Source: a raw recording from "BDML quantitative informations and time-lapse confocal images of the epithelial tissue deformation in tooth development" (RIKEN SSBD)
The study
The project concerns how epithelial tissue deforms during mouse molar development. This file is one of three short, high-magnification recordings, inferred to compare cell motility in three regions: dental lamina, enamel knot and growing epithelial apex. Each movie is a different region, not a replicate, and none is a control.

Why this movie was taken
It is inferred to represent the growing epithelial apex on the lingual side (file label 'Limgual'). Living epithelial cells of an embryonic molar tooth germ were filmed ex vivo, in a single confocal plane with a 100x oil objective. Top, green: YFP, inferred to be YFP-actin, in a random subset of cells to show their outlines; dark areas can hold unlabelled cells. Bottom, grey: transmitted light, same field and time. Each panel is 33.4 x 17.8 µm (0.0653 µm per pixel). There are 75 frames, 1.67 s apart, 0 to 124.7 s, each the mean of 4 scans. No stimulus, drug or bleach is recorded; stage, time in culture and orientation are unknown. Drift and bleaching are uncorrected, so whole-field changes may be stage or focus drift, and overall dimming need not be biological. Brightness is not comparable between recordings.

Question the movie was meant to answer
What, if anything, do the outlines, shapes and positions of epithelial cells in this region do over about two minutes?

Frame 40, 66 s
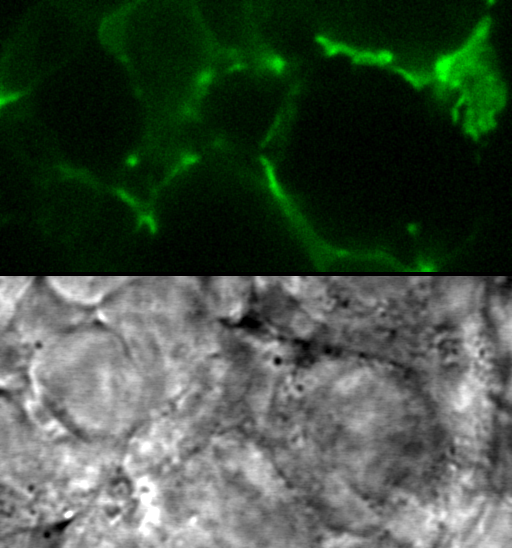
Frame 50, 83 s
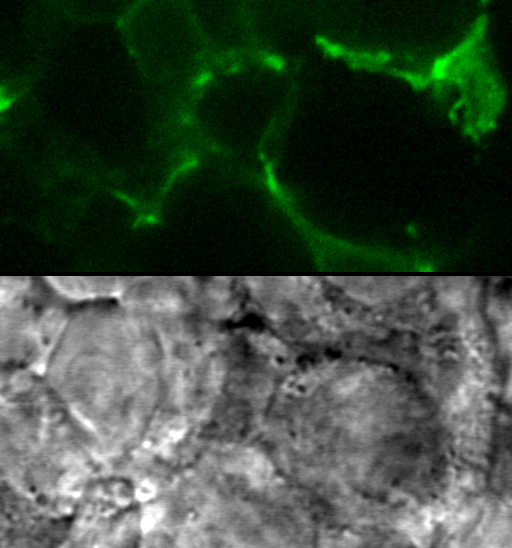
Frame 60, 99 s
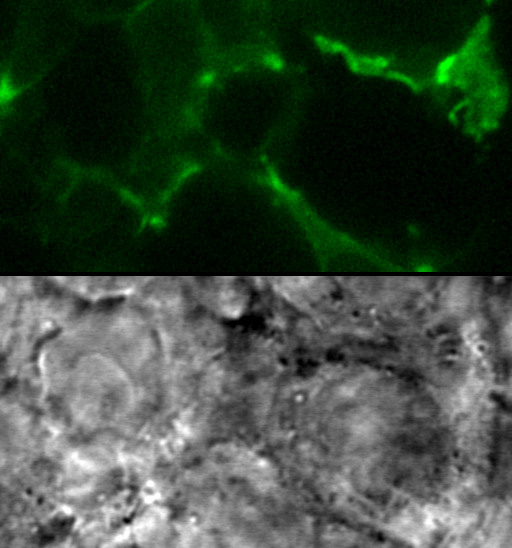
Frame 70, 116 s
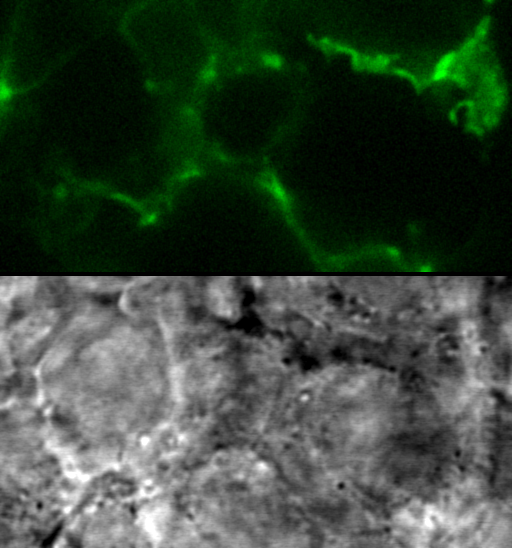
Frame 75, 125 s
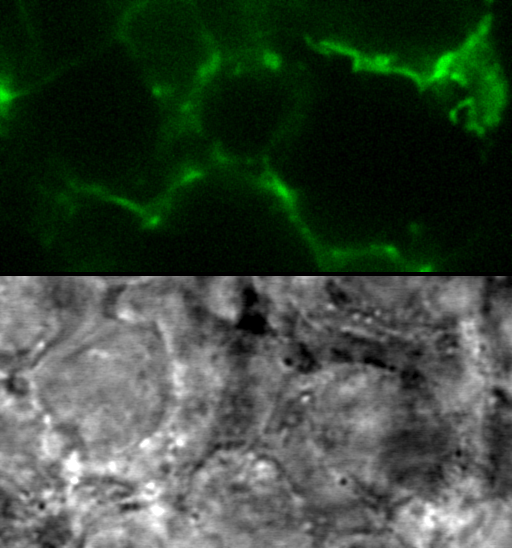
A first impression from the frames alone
Distant places switch state together and return, suggesting a shared cycle of roughly 45-55 s. Frames: at 66-67 s outer and central cells touch, the large cell's lower labelled rim is arched, and a dark transmitted-light streak is seen beyond the packed group. At about 74-88 s the neighbour touches the upper cell, the rim fills into a broad wedge, and the streak is faint or absent. By 110-116 s the first contact and the arched rim are both back and the streak is prominent, although it starts to reappear earlier, near 91 s. The packed-group contact had already gone and come back between about 45 and 66 s. The notes treat the wedge as a separate local event. Inference: places some 15-20 µm apart share a driver, such as focus wander, explant rocking, a medium or temperature cycle, or a slow tissue contraction. About two cycles cannot establish periodicity.

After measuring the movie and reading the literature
Tooth-germ cells shift back and forth independently
In one film of the growing edge of a mouse tooth germ, separate spots change shape and some partly change back within a minute, but they do so at different times, so the film does not show a shared rhythm.

The claimed shared cycle fails its own test. If distant places switched and returned together, patches should look alike again at the same times. Among patches at least 12 µm apart, the correlation of recurrence patterns is 0.001 in transmitted light and -0.002 in green; replaying the same frames forward, back and forward gives 0.63 and 0.54. Only 1 of 4 patches over the named places, 18 of 120 transmitted patches and 24 of 82 green patches look more alike at 66-69 and 111-116 s than the first time does to 74-88 s. A weak coupling of a few patches could escape this test. The tests that would settle cause (z-stacks, fixed fiducials, fixed explants, a myosin inhibitor, replicates) cannot be run on these files.

What is seen is local. In one packed group, an unlabelled cell wedges between two neighbours at about 47 s, retreats by about 63 s, returns at about 72 s and withdraws by about 111 s (by eye). The two separations last about 15 and 39 s, so no period is established. The large cell's rim rises about 1.2 µm and then drops about 1.9 µm, once, ending in a different shape. The corner streak changes shape but stays visible in all 16 frames viewed. It is smallest in area at about 79 s and largest at about 89 s, whereas the rim is most raised at about 100 s.

Some measurements lean the other way. Streak darkness, unlike its area, is weaker at 73-83 s and stronger again at 106-118 s. The rim's fall and the last contact switch are only seconds apart. Right-half green similarity to frame 40 recovers slightly, from 0.89 to 0.93, and contact patches in green do show the pattern.

Could the data handling have produced it? The field jumps 4.8 µm at frames 38-40, and frames 38-39 are double exposures, as expected when scans are averaged across a jump. Rim and corner enter view only then, so the 'two cycles' rest on the packed group. A single plane can also turn up-down movement into apparent shape change. Slow one-way drift is likely too, since static structures change without returning.

The other two regions are far quieter, agreeing with the probable source paper, which reports high motility at the growing apex (PMC5010284). Reversible neighbour exchange from random fluctuation is known in fly epithelium (PMC5703647). I infer locally independent movement (about 85%); whether it is active is untested.

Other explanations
(a) Cyclic focus wander or explant rocking, about 4%: should bring the whole field back; 0.001 and -0.002 distant recurrence correlation speaks against, as does the spot's fading (contrast 4.2, brief rise to 5.1, then 1.3 and 1.7 at the end) and the absence of a cycle in sharpness. (b) Slow one-way z drift: about 50% likely as a contributor; for, steady loss of similarity, fading spot, left sharpness falling 18.7 to 14.9 while right rises 9.3 to 10.6, which could be tilt; it cannot alone give reversals. (c) Medium or temperature cycle, about 2%: none recorded, no shared recurrence. (d) Slow coordinated contraction, about 4%: near-coincidence at 106-111 s for; no shared recurrence against. (e) Field jump at 62-66 s disturbing the tissue, about 15% as a contributor: timing for; the neighbour's retreat began before it, by about 57-61 s, and the first exchange was at about 46 s. (f) Local events separately crossing a fixed plane by axial movement of single cells: not excluded, counted within the best explanation.

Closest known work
PMC5010284 (opened, passages): probable source; same tissue, label and regions; reports high GAE motility, no shared cycle. PMC5703647 (opened, passages): nearest for the local event; reversible neighbour exchange from stochastic junction fluctuations in the fly notum. Here the exchange is in one mouse tooth-germ group, in a single plane with patchy label, over tens of seconds. PMC5110244 (opened, passages): zebrafish optic cup cell oscillations, mostly uncorrelated between neighbours; here no periodic pulsing is established. PMC6235569 (abstract only): collective oscillation after imposed shear; resembles the claim, but with an imposed trigger. Left as new: nothing for the shared cycle; for the reversible contact, only one possible example in another tissue.

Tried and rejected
Best-lag correlations (0.7-0.9) were rejected as evidence of coupling because unrelated smooth series give medians of 0.84-0.97. The ridge and edge detectors for the contact were noisy, and the path tracker missed the 70 s retreat, so contact times are by eye. Streak area and darkness disagree, so the streak claim depends on the measure. The 0.15 return threshold tracks how mobile a movie is, not whether it cycles. The synchrony test uses fixed patches, so moving structures lower its sensitivity; its palindrome control is a strong, exact return, and a weak or few-patch coupling could escape it. Tests that cannot be run here: fixed fiducials, z-stacks, fixed explants, myosin inhibitor, replicates. Six literature searches found no report of a shared cycle; they cover only titles and abstracts of open papers.

